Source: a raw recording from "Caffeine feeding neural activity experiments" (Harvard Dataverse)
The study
Five starved, tethered female Drosophila were imaged in repeated 4-min trials before, during and after drinking sucrose alone (one fly), or sucrose with 8 mg/ml (one) or 40 mg/ml caffeine (three), to compare neural activity and behaviour. Controls are pre-feeding trials and the sucrose-only fly; trials of one fly are repeated measures.

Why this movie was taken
It is a post-feeding trial of high-caffeine fly 1 (starved 21-23 h; 40 mg/ml caffeine + 8 mg/ml sucrose), on an air-supported ball, starting 14.0 min after its feeding trial began. All neurons express GCaMP6f and tdTomato. Top left: two-photon cross-section of the cervical connective, dorsal up (inferred), axons as ellipses, paired giant fibres at the dorsal midline; green GCaMP6f (calcium), magenta tdTomato (anatomy); not motion-corrected; 0.48 µm/px across. Top right: motion-corrected GCaMP dF/F (black 0 or less, blue 40%, red 100%, orange 200%, yellow 300%, white 400% or more), relative to this trial's dim frames; residual motion can mimic signal, mainly at edges. Bottom: side camera, head right, scale unknown. 243 frames, 0.986 s each (16 scans averaged), 0-239.5 s; fast movements blur and steps are unresolved.

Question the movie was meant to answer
Does activity in the connective change during this trial, where and when, and how does it relate to the fly's behaviour?

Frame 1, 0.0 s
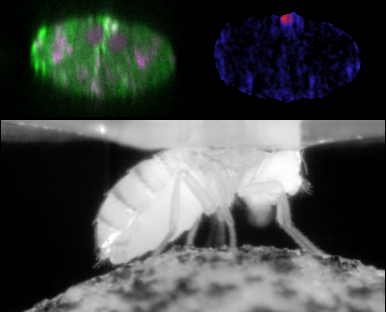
The cervical connective is the fly's neck nerve cable. Descending axons carry commands from the brain to the leg, wing and abdominal circuits of the ventral nerve cord, and ascending axons return body-state signals. Spikes open calcium channels, so GCaMP6f brightens as axons fire, with lag and over about a second of averaging here; tdTomato marks anatomy regardless of activity. The paired giant fibres, large axons of the escape pathway, are the two round profiles beneath the dorsal midline, where tdTomato outweighs GCaMP, suggesting low resting calcium. Caffeine is known to block adenosine receptors and inhibit phosphodiesterases and, at high doses, to release calcium from internal stores; in flies it also keeps animals awake through dopamine, without the one known adenosine receptor (PMC4751479). The trial asks whether 40 mg/ml changes connective traffic and behaviour.

At the start, most axons are near their own baseline, with dF/F close to zero across the section. The exception is a small dorsal midline group above one giant fibre, at about 100%, probably a few active axons, though its edge position leaves residual motion possible. The fly holds still for this second, its ball, forelegs and hind legs sharp, but its proboscis hangs out as a soft blur, so it is probably extending repeatedly. Its abdomen is swollen, the pale side membrane stretched between the plates, consistent with a recent large meal, although eggs could contribute.

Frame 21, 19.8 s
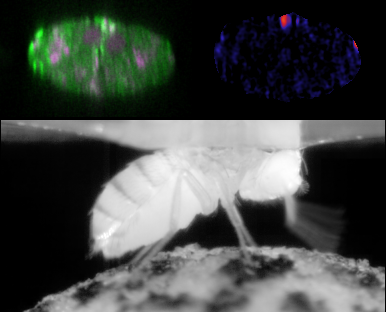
The fly switches from whole-leg movement to front-leg movement, pausing on the way. From 2 s its legs and the ball blur, fitting walking or pushing, with direction unresolved. At 3-8 s the abdomen is curled, a hind leg trails behind it and the proboscis hangs out, possibly grooming or struggling. The ball sharpens at 10.8 and 14.8 s, between further bursts. Now the middle and hind legs brace on a still ball while the forelegs sweep repeatedly ahead of the head, probably foreleg rubbing.

The axons show no sustained, connective-wide rise matching the leg activity. Two dorsal midline sites behave differently. The one active at the start fades by 3 s and returns now at about 130%, both times on a still ball. A neighbour nearer the midline pulses to about 90% at 5-7 s and peaks near 170% at 9.9 s, during movement. Separate axons firing in bouts fit this better than a steady caffeine-driven rise. At 9.9 s dorsolateral, lateral and central spots of about 80% join in; the section is smeared then, so motion may contribute, as it may to the new lateral-edge spot now. The giant fibres stay dim. Caffeine's role cannot be judged from this interval alone.

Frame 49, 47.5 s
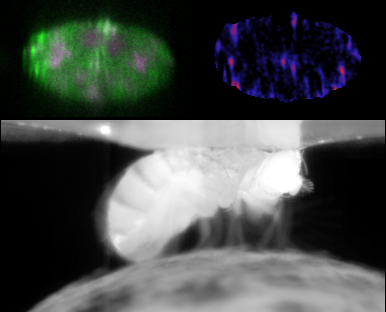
The fly holds a braced stance for more than 20 s, then returns to vigorous whole-body movement. Until about 45 s its middle and hind legs mostly support it on a still ball while the forelegs sweep in bouts, pausing at 24.7 s, with brief whole-body shifts around 28.7 and 36.5 s. By 47.5 s all visible legs and the ball blur and the abdomen curls down and forward, fitting fast walking or struggling.

During the stance, most axons stay near baseline. The still-ball dorsal midline site is the exception: it peaks at about 240% at 20.8 s, fades over three seconds, and fires again at about 170% at 31.7 s, each time during foreleg sweeping. It is silent at 38.6 and 42.6 s although sweeping continues, so sweeping alone does not evoke it. As the vigorous bout begins at 46.5 s, spots of about 60-90% appear on both sides, centrally and at the other dorsal midline site. Descending drive and ascending leg feedback could both contribute, as walking recruits many descending axons in other recordings (PMC9605690). The section blurs and shifts at the same time, so motion may add to this pattern. The giant fibres show no clear rise.

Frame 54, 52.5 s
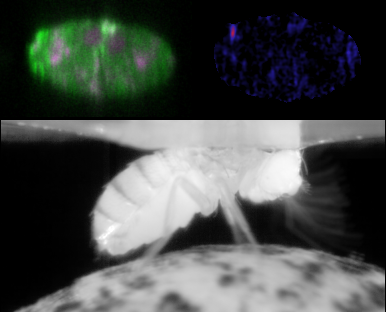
The fly ends its vigorous bout and returns to the braced, foreleg-sweeping stance. All visible legs and the ball blur at 49.5 and 50.5 s, with a partial let-up at 48.5 s. By 51.5-52.5 s the middle and hind legs plant, the ball stills and the abdomen uncurls backward while the forelegs fan out ahead of the head.

Connective activity follows the whole-body movement more closely than the foreleg sweeping. Lateral and central spots strengthen with the fastest movement, weaken at 48.5 and 51.5 s, and almost vanish by 52.5 s. The dorsal midline group and one dorsolateral spot reach about 200% and stay bright through both let-ups; only the dorsolateral spot persists now, at about 100%. This persistence suggests real calcium in a few axons, some perhaps lingering after firing, whereas the brief scattered spots could be motion. Whether these axons carry descending commands or ascending feedback is unresolved. The giant fibres stay dim, giving no sign of escape-pathway recruitment.

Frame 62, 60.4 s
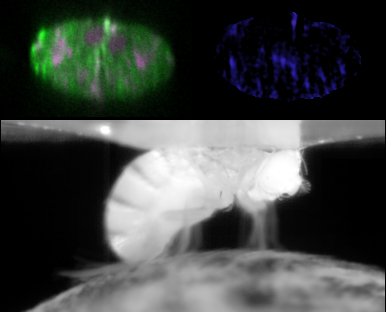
The fly gives up the foreleg-sweeping stance for another whole-body bout, and its connective responds more at the onset than throughout. The forelegs sweep over a nearly still ball through 55.4 s, then begin lowering at 56.4 s as other legs start to move. By 57.4 s all visible legs and the ball blur and the abdomen begins curling down; it re-extends for a second at 58.4 s while the forelegs sweep. At 60.4 s it is strongly curled and a hind leg trails behind, fitting walking or struggling.

Axons are near baseline just before the switch. At 57.4 s spots of about 60-80% appear dorsolaterally, laterally, centrally and at the dorsal midline. The dorsolateral spot peaks near 150% at 58.4 s, and by 59.4 s only it stays strong, at about 80%, despite heavy ball blur. This weakens my earlier link between scattered spots and the fastest movement: they may reflect a brief start-related burst or a motion jolt. The dorsolateral spot's return at its earlier site favours a real axon active during vigorous bouts. Now it has dimmed to about 30%, while the dorsal midline site is rising again, to about 60%. The giant fibres stay dim.

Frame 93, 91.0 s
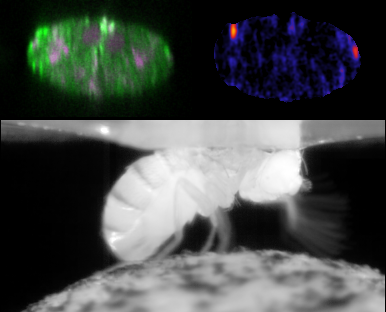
The fly keeps switching between whole-body movement and foreleg sweeping, and different axons follow different parts of this cycle. Legs and ball blur until 67 s; at 68.3 s the fly braces and sweeps its forelegs. From 70 to 80 s the abdomen curls, a hind leg often trails and the ball keeps moving. A foreleg sweep interrupts at 81.2 s, another bout follows, and by 91.0 s the middle and hind legs brace on a still ball while the forelegs sweep.

The dorsal midline axon holds near 200% from 62.3 to 65.3 s, with weaker central and lateral signals. The dorsolateral axon rises with them but peaks later, near 250% at 67.3 s, and is still above 200% once the fly has braced. Through the curled phase it is silent, while the midline axon bursts to about 200% at 74.2 s. By 86.1 s nearly all axons sit at baseline despite heavy ball blur, so vigorous movement alone does not evoke the signal.

Now the dorsolateral axon is again about 200%, with a spot at the opposite lateral edge near 120%. The two also rose together at 67 and 82 s. Since a sideways shift should not brighten opposite edges together, shared firing is likelier than motion. The giant fibres stay dim.

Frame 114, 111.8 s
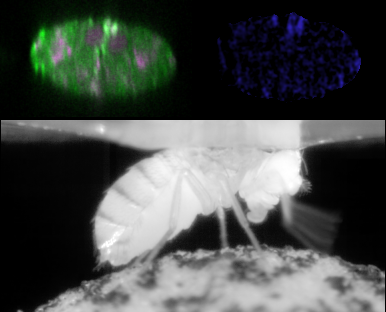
The fly goes through another whole-body bout and returns to its braced stance, and the dorsolateral and dorsal midline axons separate. The fly stands still with its forelegs down at 93.0 s. At 95.0 s all visible legs and the ball blur; at 98-100 and 104-107 s the abdomen is tightly curled with the legs under the body, and by 111.8 s the middle and hind legs plant, the abdomen extends back and the forelegs sweep.

The dorsolateral axon, with weaker lateral and central spots, reaches about 120% at 95.0 s and 170% at 101.9 s, but is silent in both tightly curled phases. The midline axon fires in those same phases, reaching about 200% at 99.0 and 106-108 s. All axons are at baseline now. Foreleg sweeping on a still ball accompanied strong dorsolateral signal at 91.0 s but none now, weakening my idea that this axon marks that posture.

Now the proboscis hangs partly extended, as it does at 98-99 and 105-106 s. Dorsolateral quiet may therefore accompany proboscis lowering, through altered neck traffic or a shifted imaging plane, but the midline axon does not share it. The giant fibres stay dim.

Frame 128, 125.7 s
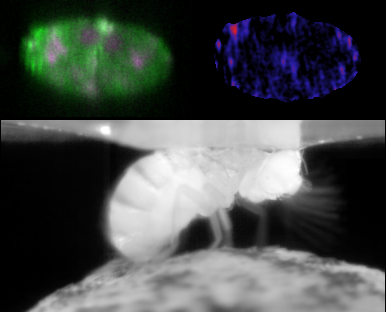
The fly completes another whole-body bout, and its axons respond briefly near its start and again as it slows. At 113.8 s the forelegs pause on a still ball, with the connective near baseline. From 114.8 s the ball moves; by 116.8 s the legs blur, and from 118.8 to 124.7 s the abdomen curls and a hind leg often trails behind, fitting walking or struggling. Now the ball slows, the middle legs plant and the forelegs sweep up to antennal height, possibly head grooming.

Central signals of about 60% appear at 115.8 s, and the dorsolateral axon reaches about 120% at 117.8 s, before the abdomen curls tightly. During the curl it falls silent, while the dorsal midline axon peaks at about 200% at 119.8 s and then fades. Nearly all axons are at baseline from 121.7 to 123.7 s despite vigorous movement, again separating activity from vigour. The dorsolateral axon returns now at about 100%, with weaker lateral and central spots, so it is active on both sides of the curl; the section is also smeared and displaced, so motion may contribute.

The proboscis hangs down at 113.8 and 119.8-123.7 s with a quiet dorsolateral axon and looks retracted at 117.8 s and now, supporting that link. The giant fibres stay dim.

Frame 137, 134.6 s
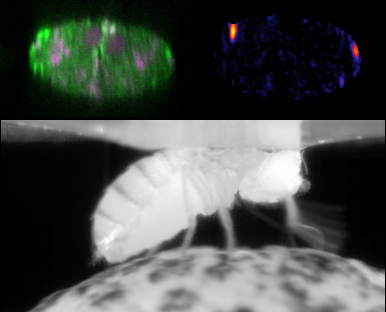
The fly resumes whole-body movement, so 125.7 s was a brief let-up rather than the end of the bout as I wrote. By 126.7 s all visible legs and the ball blur and a hind leg trails behind; at 128.7 s the abdomen is tightly curled and the forelegs are lowered to the ball. From 130.6 s the abdomen extends and the forelegs sweep again, and by 132.6 s the middle and hind legs plant on a stilling ball.

The dorsolateral axon reaches about 260% at 126.7 s, drops to about 60% at 128.7 s, then climbs as the abdomen extends to about 350% at 131.6-132.6 s. The opposite lateral spot rises and falls with it, peaking near 250%. Now both have begun to decline on a still ball, to about 300% and 160%, after the weaker lateral and dorsal midline signals fade. Several seconds of strong signal after the ball stills suggest sustained firing rather than a motion jolt, and simultaneous brightening at opposite edges also argues against sideways motion. Abdominal extension or foreleg sweeping may contribute, but neither sufficed at 111.8 s. The giant fibres stay dim.

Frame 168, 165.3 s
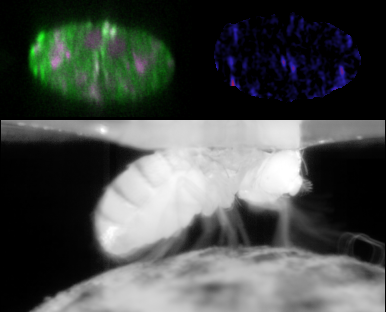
The fly alternates short bouts with foreleg sweeping, then stands with its proboscis moving, and the connective quietens before leg movement resumes. After standing with its forelegs down, it moves its whole body at 139.5, 144.5 and 147.5-149.4 s, with sweeping between; from 150.4 s the forelegs sweep before the face on a stilling ball, fitting head grooming. From 155 to 163 s its stance is nearly still while the proboscis leaves an extended blur, suggesting repeated extension and retraction.

The dorsolateral axon runs down to about 40% by 138.6 s while posture hardly changes, so extension and a retracted proboscis do not sustain it. It rebounds to about 140% with central and lateral spots at 139.5 s and again at 149.4 s, but not in the 144.5 s burst. A medial neighbour brightens at 150.4 s and a spot on the other side at 152.4 s, possibly axons linked to head grooming. The still-ball dorsal midline site returns briefly at 146.5 s, at about 60%.

Nearly all axons are at baseline during proboscis movement. Ascending neurons that ramp up over successive extensions are known (PMC10076225), but no comparable ramp is visible here, and leg stillness could explain the quiet equally. Now legs and ball blur again, with only weak central and lateral signals. The giant fibres stay dim.

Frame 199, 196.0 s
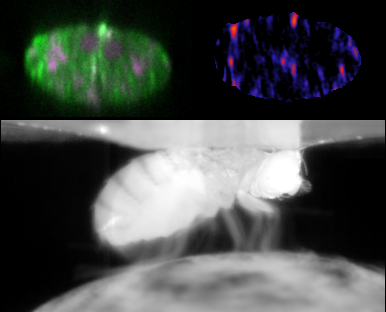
The fly moves in short bursts between spells of foreleg sweeping, then returns to whole-body movement, and a set of axons reactivates together. The ball blurs strongly at 169-171 s; by 180.1 s the middle and hind legs brace on a still ball while the forelegs sweep, with one-second body movements at 174.2 and 183.1 s. At 186.1 s the forelegs reach antennal height, probably head grooming. After another shift at 190.0 s and more sweeping, legs and ball blur again now and the abdomen is recovering from a curl.

At 169.2 s the dorsolateral axon reaches about 150% with central and lateral spots near 100%, and the dorsal midline axon follows at about 160% at 170.2 s. Central and lateral signals flicker at 174.2 and 183.1 s, but nearly all axons are silent at 175-181 s. The dorsolateral axon returns weakly at 191.0 s, and now it and the dorsal midline axon reach about 150%, with central and lateral spots near 100%. These spots recur at the same sites with each burst of body movement, favouring real axons, and tdTomato does not brighten at the central ones.

The proboscis is partly lowered during the silence despite active forelegs, so leg stillness is not required; but it also appears lowered at 170.2 s, so lowering does not ensure quiet. The giant fibres stay dim.

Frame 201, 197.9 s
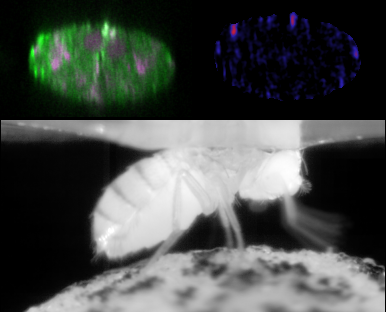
The fly pauses its whole-body bout within about two seconds, and most of the co-activated axons quieten before its posture has fully settled. At 196.9 s the middle legs plant, the ball slows and the forelegs begin sweeping ahead. By 197.9 s the middle and hind legs brace on a still ball, and the abdomen has uncurled slightly.

The central and flanking lateral signals halve by 196.9 s and are gone now, fitting a brief burst tied to vigorous movement. The dorsolateral axon and dorsal midline axon stay near 130-145% at 196.9 s and fall to about 80-95% now. Because they outlast the movement and fade gradually, real calcium is likelier there, probably from tapering firing plus slow calcium clearance.

The faint rounded blur now below the head is probably the partly extended proboscis, so its lowering again does not require complete quiet. The giant fibres stay dim, giving no sign that the escape pathway helps stop the bout.

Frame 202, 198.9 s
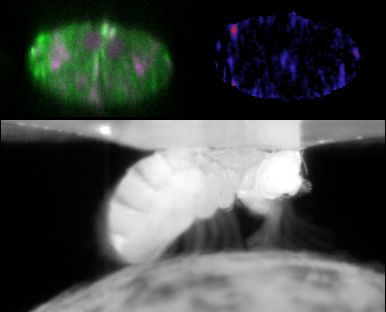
The fly starts another whole-body bout within about a second, so what I called the end of the bout at 197.9 s was only a brief pause. All visible legs and the ball now blur and the abdomen curls down and forward, fitting walking or struggling.

The axons do not restart together with the legs. The dorsolateral axon holds at about 100%, while the dorsal midline axon drops to about 40% just as movement resumes. The two therefore probably carry different signals, although the midline axon may simply lag the legs by about a second, as averaging and calcium kinetics would allow. The central signals return only weakly, at about half their level at 196.0 s, so the restart has not yet evoked a comparable burst. The opposite lateral spot persists, but a new ventrolateral speck at the section's edge may be motion. The giant fibres stay dim, so nothing suggests that the escape pathway triggers the restart.

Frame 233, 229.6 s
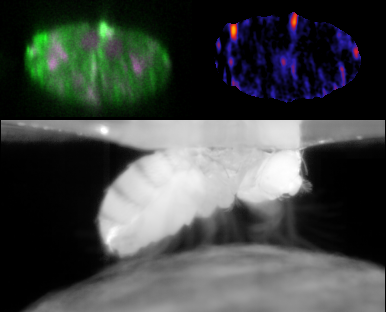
The fly alternates between vigorous movement with the proboscis held in and a curled state with it hanging out, and the dorsolateral axon follows this difference better than leg vigour. From 199.9 to 203.9 s it holds at about 140-210%, joined by the dorsal midline axon near 190% and lateral and central spots near 100% at 202.9 s. The abdomen is strongly curled at 201.9-202.9 s, so curling alone does not silence it. From 206 to 215 s the abdomen stays curled, the proboscis hangs down and a hind leg often trails: the dorsolateral axon is silent although the legs and ball blur.

As the abdomen extends at 216.7-218.7 s the axon returns at about 80-105% with the proboscis still lowered, so lowering alone does not silence it either. It is silent again at 224.7 s, curled and proboscis out, and now reaches about 225% with the abdomen partly extended. Posture-related descending or ascending traffic could explain this, but an altered imaging plane remains possible.

The dorsal midline axon is partly independent: it bursts above 200% at 212.8 and 215.7 s while the dorsolateral axon is silent, and is near 190% now. The opposite lateral spot follows the dorsolateral axon instead. The giant fibres stay dim.

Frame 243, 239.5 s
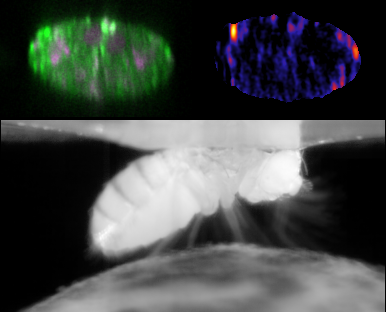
The fly passes from the curled state, proboscis out, to foreleg sweeping with the abdomen extended, and the dorsolateral axon reactivates; the supporting legs and ball keep moving throughout. At 230.6-234.6 s the abdomen is curled and the proboscis lowered. The dorsolateral axon is still near 200% at 230.6 s, probably residual calcium, and reaches baseline by 233.6 s, while the dorsal midline axon independently climbs to about 220% at 235.5 s. By 236.5 s the proboscis is retracted and the forelegs sweep, but the dorsolateral axon is only at about 60%. It reaches about 200% at 237.5 s as the abdomen straightens, and now about 350%, with the opposite lateral spot near 170%, repeating the bilateral pattern of 131-134 s.

Proboscis retraction and abdominal extension come within about a second of each other, so calcium lag prevents separating them, and 111.8 s showed extension alone is insufficient. Posture feedback or posture commands could drive the axon; imaging-plane shift remains possible.

Across the trial, activity is intermittent and localised, without sustained connective-wide rise or clear giant-fibre activation. Attributing any of it to caffeine requires the pre-feeding and sucrose trials.

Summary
Descending axons carry brain commands through the neck connective, and ascending axons return body-state signals. Calcium entering during spiking brightens GCaMP6f. The fly alternated between whole-body bouts, probably walking or struggling, and braced foreleg sweeping, with long, mostly still stances at about 19-45 and 153-163 s and shorter, mixed episodes otherwise. At 155-163 s it stood nearly still while its proboscis moved.

Activity stayed sparse, but four patterns recurred. Central spots and lateral spots on both sides rose together in bursts lasting one to a few seconds during body movement. One dorsal midline axon fired in bouts of about 150-220%, almost only while the ball moved. A neighbouring midline site fired mainly on a still ball (0, 20.8, 31.7, 146.5 s). The dorsolateral axon first appeared weakly at 9.9 s and recurred about twenty times, peaking near 350% at 132 and 239.5 s, together with a spot at the opposite lateral edge. The giant fibres stayed dim, below about 25%. Much movement occurred with quiet axons (86.1, 123.7, 144.5 s).

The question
The movie answers this largely. Activity changes, locally and in episodes, at the dorsal midline, dorsolaterally, at the opposite lateral edge and in the central and lateral set. No frame shows a sustained connective-wide rise or clear giant-fibre activation.

Its relation to behaviour differs by axon. The central set follows ball movement most closely. The dorsolateral axon follows this set by about a second and can outlast it: it exceeded 50% in 70% of frames with a moving ball and the abdomen not tightly curled, 25% with it curled, and 15% with a still ball. Foreleg sweeping does not predict it: strong at 134.6 s, absent at 111.8 s. Axon direction, command versus feedback, and causality remain unknown. A caffeine effect cannot be judged without this fly's pre-feeding trial and matched sucrose-only trials; an unfed trial of another fly shows comparably sparse signals, so sparse firing itself needs no caffeine.

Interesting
1. The dorsolateral axon is usually quiet when the proboscis hangs out, especially with the abdomen curled, and more often active when it is in. It may carry proboscis- or posture-related signals. Confidence is moderate: 217.7 s is an exception, it ran down by 138.6 s without a posture change, proboscis position is partly hidden by the forelegs, and the imaging plane may shift. Track both body parts and evoke proboscis extension with sugar.

2. Two neighbouring dorsal midline sites separate, one firing during movement and one mainly on a still ball; the movement axon also fires while the dorsolateral one is silent (74, 99, 213-216, 235 s). Independence is fairly certain, the roles unknown. Label candidate axons sparsely and image faster.

3. The dorsolateral and opposite lateral spots rise and fall together throughout (correlation 0.95), like known left-right pairs of ascending and descending axons (PMC6197219). Shared bilateral drive is likely; sideways motion should not brighten both edges together, but tdTomato also rises somewhat at both, so depth shifts or signal bleed-through may contribute. Trace the axons.

